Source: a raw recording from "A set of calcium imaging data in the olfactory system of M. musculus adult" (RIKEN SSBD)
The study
In vivo two-photon GCaMP imaging of sensory neurons, their axon terminals in olfactory bulb glomeruli, and mitral/tufted cells, comparing activity during nasal airflow and during odors at several dilutions.

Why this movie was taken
It is one trial of a concentration series that includes acetophenone mixtures, guaiacol mixtures and blanks. The mouse is tracheotomized, with artificial sniffing (one cycle per 0.6 s, inferred). GCaMP3, brighter when calcium rises, is in mitral/tufted cells; the structures are inferred to be their dendrites in glomeruli. The odor is a mixture containing acetophenone, 1:8100 (inferred from the file label; proportions unknown). Stimulus times are not recorded; onset at about 55 s is inferred from other trials, offset unknown. Both panels show the same 509 x 24 µm strip (0.66 µm per displayed pixel). Top: fluorescence, lightly smoothed. Bottom: dF/F against the 48-53 s mean, 4 µm blur: black no change, red +30%, yellow +80%, white +150% or more, blue -25%, cyan -50%. 207 frames, 0.106 s apart, each the mean of 3 scans, cover 48.0-69.8 s of a 73 s recording. Motion and bleaching are uncorrected; detector offset is not subtracted.

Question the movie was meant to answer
Does fluorescence along the strip change around the inferred odor time or with the sniff cycle, and if so where, when and in which direction?

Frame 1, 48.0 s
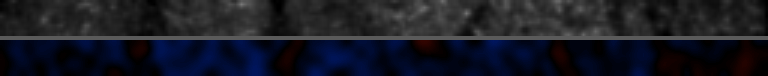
Mitral and tufted cells, the output neurons of the olfactory bulb, each send a primary dendrite into one glomerulus, where the tuft receives glutamate from axons of sensory neurons sharing one odorant receptor. Excitation opens calcium-permeable channels and GCaMP3 brightens; periglomerular and other local interneurons can restrain the tufts and the incoming terminals, so an odor may raise calcium in some glomeruli and lower it in others. In other work, nasal airflow alone also drives sensory neurons, partly mechanically, giving a sniff-locked rhythm. Here artificial sniffing sets that rhythm, and a dilute acetophenone-containing mixture will probably arrive near 55 s, testing whether odor input stands out from the airflow-driven activity.

The strip probably crosses about five glomeruli: patches of mottled, dendrite-like neuropil roughly 70-120 µm wide are separated by dim gaps that may be periglomerular cell borders or vessels. The tufts are at rest with respect to odor, with calcium signal near or slightly below the 48-53 s mean across most patches and only small, weak rises, several of them at the dim borders, where noise or slight movement weighs most. This shallow, widespread dip could be a low point of the sniff cycle, but one frame cannot separate that from noise or a small focus shift.

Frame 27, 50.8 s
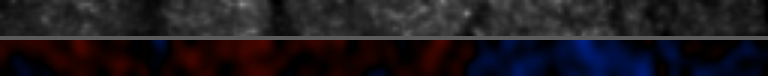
The tufts are already pulsing with the artificial sniff before any odor is expected. From 48.0 to 50.8 s calcium signal in the first, second, fourth and fifth glomeruli makes about five small rises and falls, roughly 5% either side of rest and 0.6 s apart, while the third, central glomerulus barely moves. In other work, airflow alone drives sensory axons in about half of glomeruli and mitral cell dendrites in about four fifths, with different strengths (review in PMC13116878), so airflow is the probable cause and the third glomerulus probably receives little of it.

At 50.8 s the first two glomeruli are slightly up while the fourth is already down, with the sign changing close to the dim border between third and fourth. The fourth and fifth peak slightly less than 0.1 s before the first two in each cycle, so neighbours follow the sniff at different phases. Tufts of one glomerulus share sensory input and are electrically coupled in other work, which would keep each glomerulus in step internally.

The still third glomerulus, the nearly flat borders around the second and the stable dendritic texture weaken my earlier suggestion of a uniform focus shift. No sustained change has begun.

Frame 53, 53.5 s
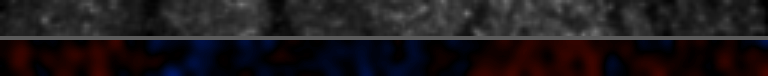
The mitral/tufted tufts keep pulsing once per artificial sniff, with a strength that varies between glomeruli and from sniff to sniff. Calcium signal in the fourth glomerulus crests at 51.2, 51.7-51.8, 52.3, 52.9 and 53.5 s, reaching about 5-10% above rest, and falls slightly below rest after each crest. The first and second crest about 0.1 s later, near 51.3, 51.8 and 52.4 s, and nearly all sink together around 52.1 s. The second then weakens: its crests near 53.0 and 53.5 s only just regain rest while the first and fourth still rise above it. The third glomerulus moves by only a few percent.

A shared rhythm with local differences in timing and size would fit airflow exciting many sensory inputs at once, with each glomerulus differing in input strength, delay and local inhibition; this is a guess. A depth shift of the whole strip would move the third glomerulus too, so it is a poor explanation. These sniff-driven swings, within about 10% of rest, set the range an odor response must exceed.

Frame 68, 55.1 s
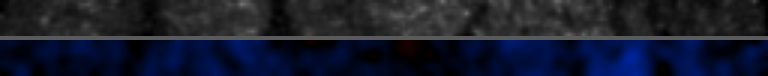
The tufts go on pulsing with the sniff around rest, and no odor response can be recognised yet. Calcium signal dips across the strip around 53.8-53.9 s, rises in the first, second and fourth glomeruli together at 54.1-54.3 s to about 5-10% above rest, falls at 54.5-54.6 s, rises again at 54.8 s and is below rest nearly everywhere by 55.1 s. The crests and troughs are about 0.6 s apart. The third glomerulus stays within about 3% of rest, probably because it receives weak airflow-driven input or strong local inhibition.

Each fall takes about 0.3 s, half a sniff. That is fast but possible for GCaMP3, whose decay took roughly 0.2 s in beating heart cells (PMC4630588), so movement in depth is not needed to explain it.

The small patch beyond the fourth glomerulus follows the same rhythm from a lower floor: it comes back to rest at 54.1-54.2 s but only part of the way at 54.8 s, and falls to about 10% below rest in each trough. Weak local inhibition or slight movement at a dim border could cause this, and it starts too early to credit to odor expected near 55 s.

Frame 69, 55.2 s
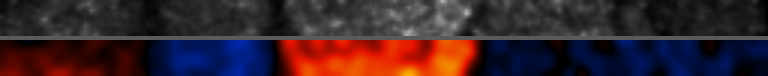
The mitral/tufted tufts of the third, central glomerulus are suddenly excited. Their calcium signal jumps from near rest to roughly 30-60% above it within one 0.1 s frame, well beyond the earlier swings. The rise fills the territory and stops at its dim borders, while its dendritic texture brightens in place. The second glomerulus stays about 10% below rest, those beyond the fourth border stay near or slightly below it, and the first rises to about 8%, marginally above its own earlier crests. Movement in depth is therefore a poor explanation.

This is probably the first odor-driven burst, close to the inferred 55 s onset, and it begins as the next airflow-driven pulse was due: sensory axons carrying a receptor for a mixture component release glutamate together, and coupled tufts fire in near synchrony. The active stretch is about 130 µm and all of it rises together, so it is probably one large glomerulus, though two adjoining ones responding alike remain possible. Its earlier quiet may mean weak airflow drive, but not poor responsiveness. The second glomerulus is only slightly below its lowest resting trough, so lateral inhibition is unproven, as is whether the response will last.

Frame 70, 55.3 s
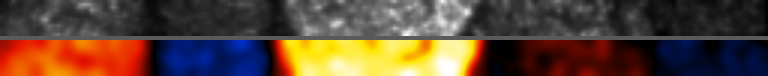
The odor-driven burst is building in the third glomerulus and has recruited the first. Within 0.1 s, calcium signal in the third glomerulus's tufts climbs from about 30-60% to roughly 80-150% above rest, and the first glomerulus reaches about 30-50%, well above its earlier swings. Its slight rise at 55.2 s was probably the start of its response.

Receptors in both probably bind mixture components. The first glomerulus's weaker, slightly later rise would fit lower-affinity input that takes longer to fire its tufts. Part of each climb may be GCaMP3 catching up with calcium that had already entered.

The second glomerulus stays about 10-15% below rest between two excited neighbours, so excitation does not simply spread through adjoining neuropil. By the 0.6 s rhythm its next airflow-driven rise should have started by now, and it has not. Interneurons may be inhibiting it, or its airflow drive may have been lost. The fourth's slight rise is still within its resting range.

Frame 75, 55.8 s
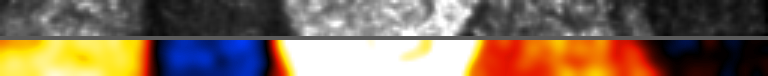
The odor response now advances in steps, with a second wave of excitation that comes with the next artificial sniff. After the first burst, calcium signal in the first and third glomeruli holds roughly level from 55.4 to 55.6 s, then climbs again at 55.7 s: the third reaches 150% or more above rest, where the display saturates, and the first about 80-100%. The two climbs start about 0.5 s apart, near the 0.6 s spacing of the pre-odor pulses, so sniff-locked odor delivery is likely. GCaMP3's slow decay would let the second add to the first.

The fourth glomerulus, which barely exceeded its resting range at the first burst, now joins, rising weakly at 55.7 s and jumping to about 30-60% by 55.8 s. The small patch beyond it, low before the odor, jumps in the same frame to about 30%. Their tufts probably receive lower-affinity input that needed more accumulated odor, or were released from inhibition. The fifth is still at rest.

The second glomerulus sinks to about 15% below rest, beyond any resting trough, and no longer follows its neighbours' rises as at 54.8 s. That strengthens the case for inhibition by local interneurons, though lost airflow drive could also lower it.

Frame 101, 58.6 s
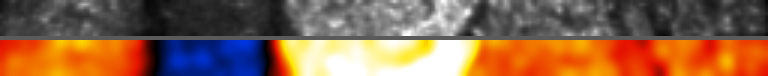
The odor response has become a sustained, sniff-locked pattern across the glomeruli, and the fifth, farthest along the strip, is now recruited. Its calcium signal leaves rest at about 56.0 s, passes 20% by 56.1 s and crests near 45% at 56.7 s and 55-60% at 57.3 s, so it starts nearly a second after the third and builds over several sniffs. Its sensory input is probably weaker, or its tufts first had to escape inhibition.

Each artificial sniff now adds a large pulse. The first glomerulus swings between about 50-65% and 90-100% above rest every 0.6 s, and the fourth between about 40-50% and 75-80%. The third stays near the display's 150% ceiling, but its raw brightness rises and falls at the same rate. The first crests earliest, the third and fourth within about 0.05 s, and the fifth about 0.2 s after the first, so each glomerulus follows the sniff at its own phase. Before the odor the first crested after the fourth, so odor input probably reaches its tufts sooner than airflow input did.

The second glomerulus stays about 15% below rest for the whole interval, its sniff pulses cut to less than half their resting size. Such steady suppression favours sustained inhibition or loss of airflow drive.

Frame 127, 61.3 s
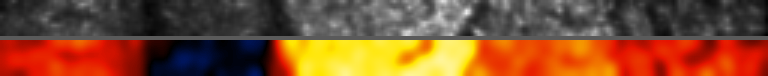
The odor response begins to fail at the end of this interval, after a steady run of sniff-locked pulses. Until 60.7 s the first and fourth glomeruli crest every 0.6 s at about 80-85% and 70% above rest, hardly weakening, and the third keeps touching the display's ceiling. The next crest, due near 61.2-61.3 s, does not come in full: calcium signal in the first stalls at about 40% and drops to 30%, the third falls from about 130% to 90%, and the fourth reaches only about 45%. A missed crest in three glomeruli is more than a sniff trough, so odor input has probably stopped at about 61 s; receptor adaptation would have shrunk the crests gradually.

Over the same half second the second glomerulus rises from about 10-15% below rest to within about 5% of it, higher than any crest it made during the odor. Opposite, near-simultaneous changes argue against bleaching or a shared focus shift. They fit odor-driven interneurons restraining these tufts and letting go as excitation weakens; returning airflow drive could also raise them.

The fifth had been fading since 58.6 s, its crests slipping from about 50% to 35%, while the first and fourth held theirs. Each glomerulus therefore has its own time course.

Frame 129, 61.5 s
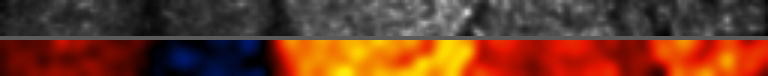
The excitatory response keeps draining from the glomeruli that responded earliest, while the late-recruited fifth pulses as strongly as before. Within 0.2 s, calcium signal steps down in the third glomerulus from about 90% to 60% above rest, in the first to about 15%, and in the fourth to about 25%. The fifth rises from about 30% to 40%, matching its recent crests and coming at its usual late phase in the sniff, so a shared focus shift is unlikely.

Sensory axons feeding the first, third and fourth glomeruli are probably releasing less glutamate, leaving their tufts to pump out and buffer calcium as GCaMP3 dims. The first is now well below the 40-50% floor of its recent sniff troughs, and its last crest was missing, so the odor leaving is a better account than a trough. The fifth probably loses its input more slowly, or is still driven by odor that lingers near more sensitive receptors.

The second glomerulus touches rest at 61.4-61.5 s and is about 5% below it a frame later. It is back within its resting range, so its suppression is lifting as its neighbours quiet.

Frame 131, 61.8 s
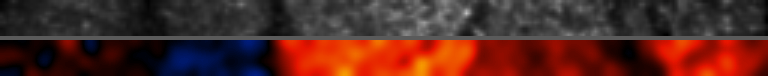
Odor-driven excitation is now fading in every responding glomerulus. Over 0.3 s, calcium signal falls step by step in the third glomerulus from about 60% to 40% above rest and in the fourth from about 25% to 15%, while the first is nearly back at rest. The patch beside the fourth, low before the odor, has also returned almost to rest. The fifth comes down from its crest, from about 40% to 25%. The third's smooth fall, losing about two thirds of its signal in roughly 0.4 s with no step at the sniff rate, fits tufts clearing calcium with little new glutamate input, at a pace set partly by GCaMP3. In the fifth, still pulsing one sniff ago, the fall may be only a trough.

The second glomerulus sinks again, to about 10% below rest, then turns back up. That is no deeper than its troughs before the odor, so it is probably the low point of a returning sniff rhythm rather than renewed inhibition.

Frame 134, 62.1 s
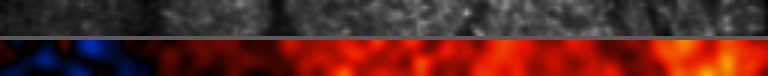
The second glomerulus is released from its suppression: between 61.8 and 62.0 s its tufts go from about 5% below rest to about 10% above it, and they stay there through 62.1 s, the first clear crest above rest in these notes since odor onset. The fourth glomerulus climbs again from about 15% to 25-30% above rest and the fifth from about 20% to 40%, while the third keeps falling, from about 40% to 25%, and the first slips just below rest. These opposite changes argue against a shared depth shift.

A new sniff has probably excited the second, fourth and fifth glomeruli, so the fourth's fade at 61.8 s was partly a trough. The second had also peaked at 61.4-61.5 s, one 0.6 s cycle earlier. Without a rebound, the first and third have probably lost most odor drive, and their tufts are clearing calcium. The second is probably regaining airflow drive as lateral inhibition lifts; the first's dip could be lingering inhibition or adapted sensory input.

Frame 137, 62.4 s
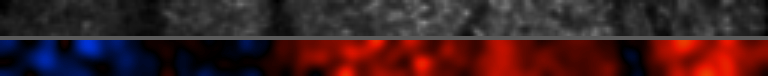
The brief sniff-driven excitation of the second, fourth and fifth glomeruli is over, and the tufts are sinking into another trough. Calcium signal in the fourth falls from about 25% to 13% above rest and in the fifth from about 40% to 23%. The patch beside the fourth slips back to rest. The low near 61.8 s, the rise by 62.0-62.1 s and this low are spaced close to one 0.6 s sniff, the same period as before and during the odor, so sniff-locked input is the probable cause.

The third glomerulus drifts down from about 24% to 16% with no rebound, and the first sinks to about 5% below rest, probably because both now receive little odor-driven glutamate. Their smooth decline beside the others' pulse makes a depth shift an unlikely cause of the rhythm.

The second glomerulus drops only slightly below rest by 62.3 s, a shallower trough than those before the odor, so its suppression has probably lifted.

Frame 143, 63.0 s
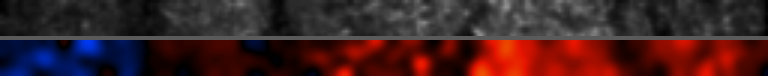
The second, fourth and fifth glomeruli complete another sniff-locked pulse. Calcium signal in the second peaks near 15% above rest at 62.6 s, clearly above its pre-odor crests, and returns almost to baseline by 62.8 s. With the crests at 61.4-61.5 s and about 62.0 s, its peaks are spaced close to one 0.6 s artificial sniff.

The fourth reaches about 28% at 62.6-62.7 s, falls to about 18%, then climbs again at 63.0 s. The fifth follows roughly 0.1 s later: it dips as the fourth first rises, peaks near 37% at 62.7 s and is still falling when the fourth rebounds. Slower sensory input or local inhibition probably sets this delay.

The first sits steadily about 8-10% below rest and the third sinks to roughly 10%, neither showing a clear pulse, which argues against a shared depth shift. The first did pulse with airflow before the odor, so it has lost that drive: its sensory axons may be adapted, or its tufts inhibited. The second has regained the drive it lost during odor, so its suppression has lifted.

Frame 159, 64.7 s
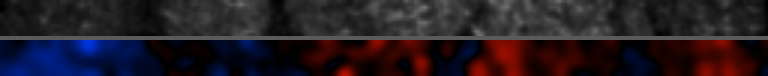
The excitation left after the odor is draining out of the fourth and fifth glomeruli, while the second keeps pulsing with the sniff. Calcium signal in the second crests at 63.3, 63.9 and 64.4 s, about 10-15% above rest with no trend in size, and returns to rest between crests. Its crests stand above those it made before the odor, so its tufts have regained airflow drive, perhaps with a rebound after inhibition.

The fourth first strengthens, cresting at about 32% at 63.2-63.3 s, higher than in the previous two sniffs, then pulses from a falling floor, with crests near 22% and 20% and a trough of about 7% at 64.7 s. The fifth also crests once per sniff, about 0.1 s later, at roughly 25%, 19% and 12%. Odor lingering near sensitive receptors could keep these two going for a few sniffs after the others quieted.

The third fades from about 10% to 4% without pulses, apart from a few small brighter spots that are probably individual dendrites. The first stays about 8-10% below rest, its pulses almost gone, through lingering inhibition or adapted sensory input; it is flat beside pulsing neighbours, so bleaching or a depth shift alone would not produce this.

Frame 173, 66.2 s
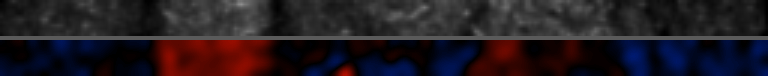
The second glomerulus's tufts are now the most active in the strip, still pulsing at the sniff rate as the odor response disappears around them. Their calcium signal crests near 14% above rest at 65.1 s, 17% at 65.6 s and 13% at 66.2 s, falling to rest at about 65.3 and 65.9 s. The tallest of these is about twice its pre-odor crests, so returning airflow drive is perhaps strengthened by rebound after inhibition.

The first glomerulus stays about 8-10% below rest until 65.4 s, then rises almost to rest at 65.7 and 66.2 s, with a dip between them. Its suppression is probably easing, letting sniff-driven input show again slightly behind the second.

The third reaches baseline. The fourth makes one clear pulse at 65.1 s, to about 15%, then flickers within a few percent of rest. The fifth slips about 5% below rest by 66.2 s, and the patch beside the fourth settles about 10% below, perhaps through late inhibition, adapted input or slow drift in depth. The second's sustained pulses beside these losses need local activity.

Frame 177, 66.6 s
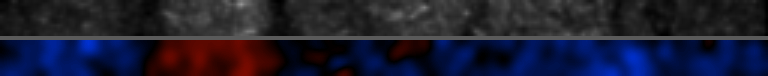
The second glomerulus's tufts complete another pulse and start the next one alone. Their calcium signal falls from about 13% above rest at 66.2 s to roughly 3% by 66.5 s, then climbs back to about 10% within 0.1 s. The lows at 65.9 and 66.5 s are one artificial sniff apart, so airflow-driven glutamate release probably still paces these tufts.

The fourth glomerulus falls with the second, from slightly above rest to about 8% below, and the first slips to roughly 9% below; neither has rebounded by 66.6 s. The second's solitary rise needs local input and cannot be a depth shift. The first trailed the second slightly in the previous sniffs, so its rise may simply be due; alternatively it and the fourth remain weakly driven because of adapted sensory axons or lingering inhibition. The third stays slightly below rest, with no sign of renewed odor drive.

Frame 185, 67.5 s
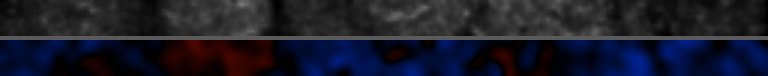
The second glomerulus's tufts go through another full pulse, and the first and fourth, which missed this one, rejoin at the next. Calcium signal in the second peaks near 17% above rest at 66.8 s, sinks to rest by 67.1-67.2 s, and is back to about 9% by 67.4 s. Its lows near 66.5 and 67.1-67.2 s are about one 0.6 s sniff apart, so airflow-driven glutamate release probably still paces it.

The fourth barely lifts at 66.8 s, falls to about 10% below rest, then reaches rest at 67.4 s. The first stays about 7-10% below rest through the second's 66.8 s crest, then climbs to within about 3% by 67.5 s. The third and fifth stay about 5% low without a matching rise, so a shared depth shift is an unlikely cause.

Both glomeruli probably receive weak airflow drive that excites them unevenly from sniff to sniff, as lingering inhibition or sensory adaptation wears off. The first rose at 65.7 and 66.2 s, failed here and rises again, so its coupling to the sniff is weak but returning.

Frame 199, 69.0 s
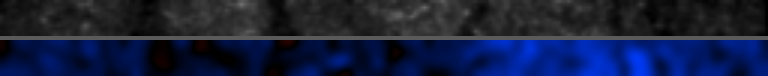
The second glomerulus's tufts keep pulsing at the sniff rate, now with the first following each time, while the fourth weakens and sinks below rest. Calcium signal in the second crests at 68.0 and 68.7 s, about 7-9% above rest, and falls to about 3-7% below rest at 67.7, 68.3 and 69.0 s. The first rises nearly to baseline at the same crests and falls to about 7-8% below it between them, so its coupling is steadier than a few sniffs ago. Both probably follow airflow-driven glutamate release.

The fourth returns to about 3% below rest at 68.0 s, then slides to about 15% below by 68.8-69.0 s with hardly any rise at the 68.7 s crest. Its airflow input may be adapted or inhibited after the odor; local movement or slow drift in depth could add to it. The third stays about 5% low without a clear pulse. The second's crests are about half as high as near 65.6 s and no taller than before the odor, so any rebound after inhibition has probably faded.

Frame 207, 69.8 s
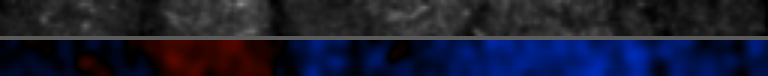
The second glomerulus's tufts complete another pulse and begin the next, with the first glomerulus following. Calcium signal in the second climbs from just below rest at 69.0 s to about 8% above it at 69.2 s, dips to about 5% below at 69.5 s and regains about 7% by 69.8 s. Its lows are close to one 0.6 s sniff apart, again fitting airflow-driven glutamate release, and its crests are back to their pre-odor size.

The first is still about 4% below rest at 69.1 s, when the second is already rising, then just passes rest at 69.2-69.3 s. It lags again at 69.6-69.7 s and nears baseline at 69.8 s. It trails the second by roughly 0.05-0.1 s, through slower or weaker input.

The fourth stays about 10-16% below rest, with only a shallow rise at each upswing, and the third and fifth stay about 5-10% low without clear pulses, so a shared depth shift cannot explain the rhythm. Adapted input, lingering inhibition or slow drift in depth could hold them down. The odor excitation is over, but the strip has not fully returned to its pre-odor state.

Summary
Mitral and tufted cells receive sensory input through dendritic tufts in glomeruli, while local interneurons can restrain them. Before 55 s, calcium in the first, second, fourth and fifth glomeruli pulsed every 0.6 s, within about 10% of rest, probably driven by airflow; the third barely moved. At 55.2 s the third jumped 30-60% above rest within one 0.1 s frame, and from 55.7 s it often reached the display's 150% ceiling. The first was clearly excited by 55.3 s, the fourth by 55.8 s and the fifth from 56.0 s, probably because their inputs differ in affinity, strength or inhibition. About ten sniff-locked pulses followed, while the second stayed about 15% below rest, probably through lateral inhibition or lost airflow drive. Full crests stopped after 60.7 s, so odor input probably ended near 61 s. The first was near rest by 61.8 s and the third near 10% by 63 s, but the fourth and fifth pulsed above rest for several more sniffs. The second recovered at 61.4-62.1 s and pulsed to 69.8 s, its crests (up to 17%) at first taller than before the odor. The first sank below rest and lost its pulses until about 65.5 s; the fourth ended 10-16% below.

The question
For odor, yes: calcium signal changes abruptly at 55.2-55.3 s, next to the inferred onset. It rises in the first, third, fourth and fifth glomeruli and falls in the second, and such opposite signs cannot come from a shared focus shift. In a blank trial of the same strip no glomerulus averages more than about 8% from rest between 55.5 and 61 s, and the second goes slightly up, not down, so a change of flow alone does not explain it. Stimulus times remain unrecorded. For sniffing, also yes: a 0.6 s rhythm is present before, during and after the odor and throughout the blank. Odor enlarges it about fivefold in the first glomerulus and two- to threefold in the fourth and fifth, and cuts it by more than half in the second. Phase differs too: during odor the first crests about 0.2 s before the fifth, whereas before the odor it crested slightly after it. No airflow trace ties these phases to inhalation.

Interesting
1. The second glomerulus loses its airflow-driven pulses during odor, then pulses above its earlier size. Suppression is near certain, because it recurs with a guaiacol mixture at the same dilution and not in the blank. Rebound is likely but uneven: it is strong here and in one of the three guaiacol trials examined, and weak or absent in the other two. In awake mice, stronger excitation also comes with stronger suppression in some mitral/tufted glomeruli (PMC11908152). Test: block GABA receptors locally, and image sensory terminals to separate lost input from inhibition.

2. Glomeruli are recruited over about 0.8 s, and the fourth and fifth go on pulsing for several sniffs after the others stop. Higher-affinity receptors clearing odor slowly, different mixture components or escape from inhibition could set this; the order is clear, the cause a guess. Test: present single components across dilutions with recorded odor onset and offset.

3. The first glomerulus falls about 8-10% below rest after its response and nearly stops following the sniff for about 3 s. Adapted sensory axons or lingering inhibition could explain this. The undershoot recurs in the three guaiacol trials and is absent in the blank, so bleaching is an unlikely cause. The fourth's late sinking is not repeated in those trials, so drift in depth remains possible there. Test: image sensory terminals of the first glomerulus across the odor's end.

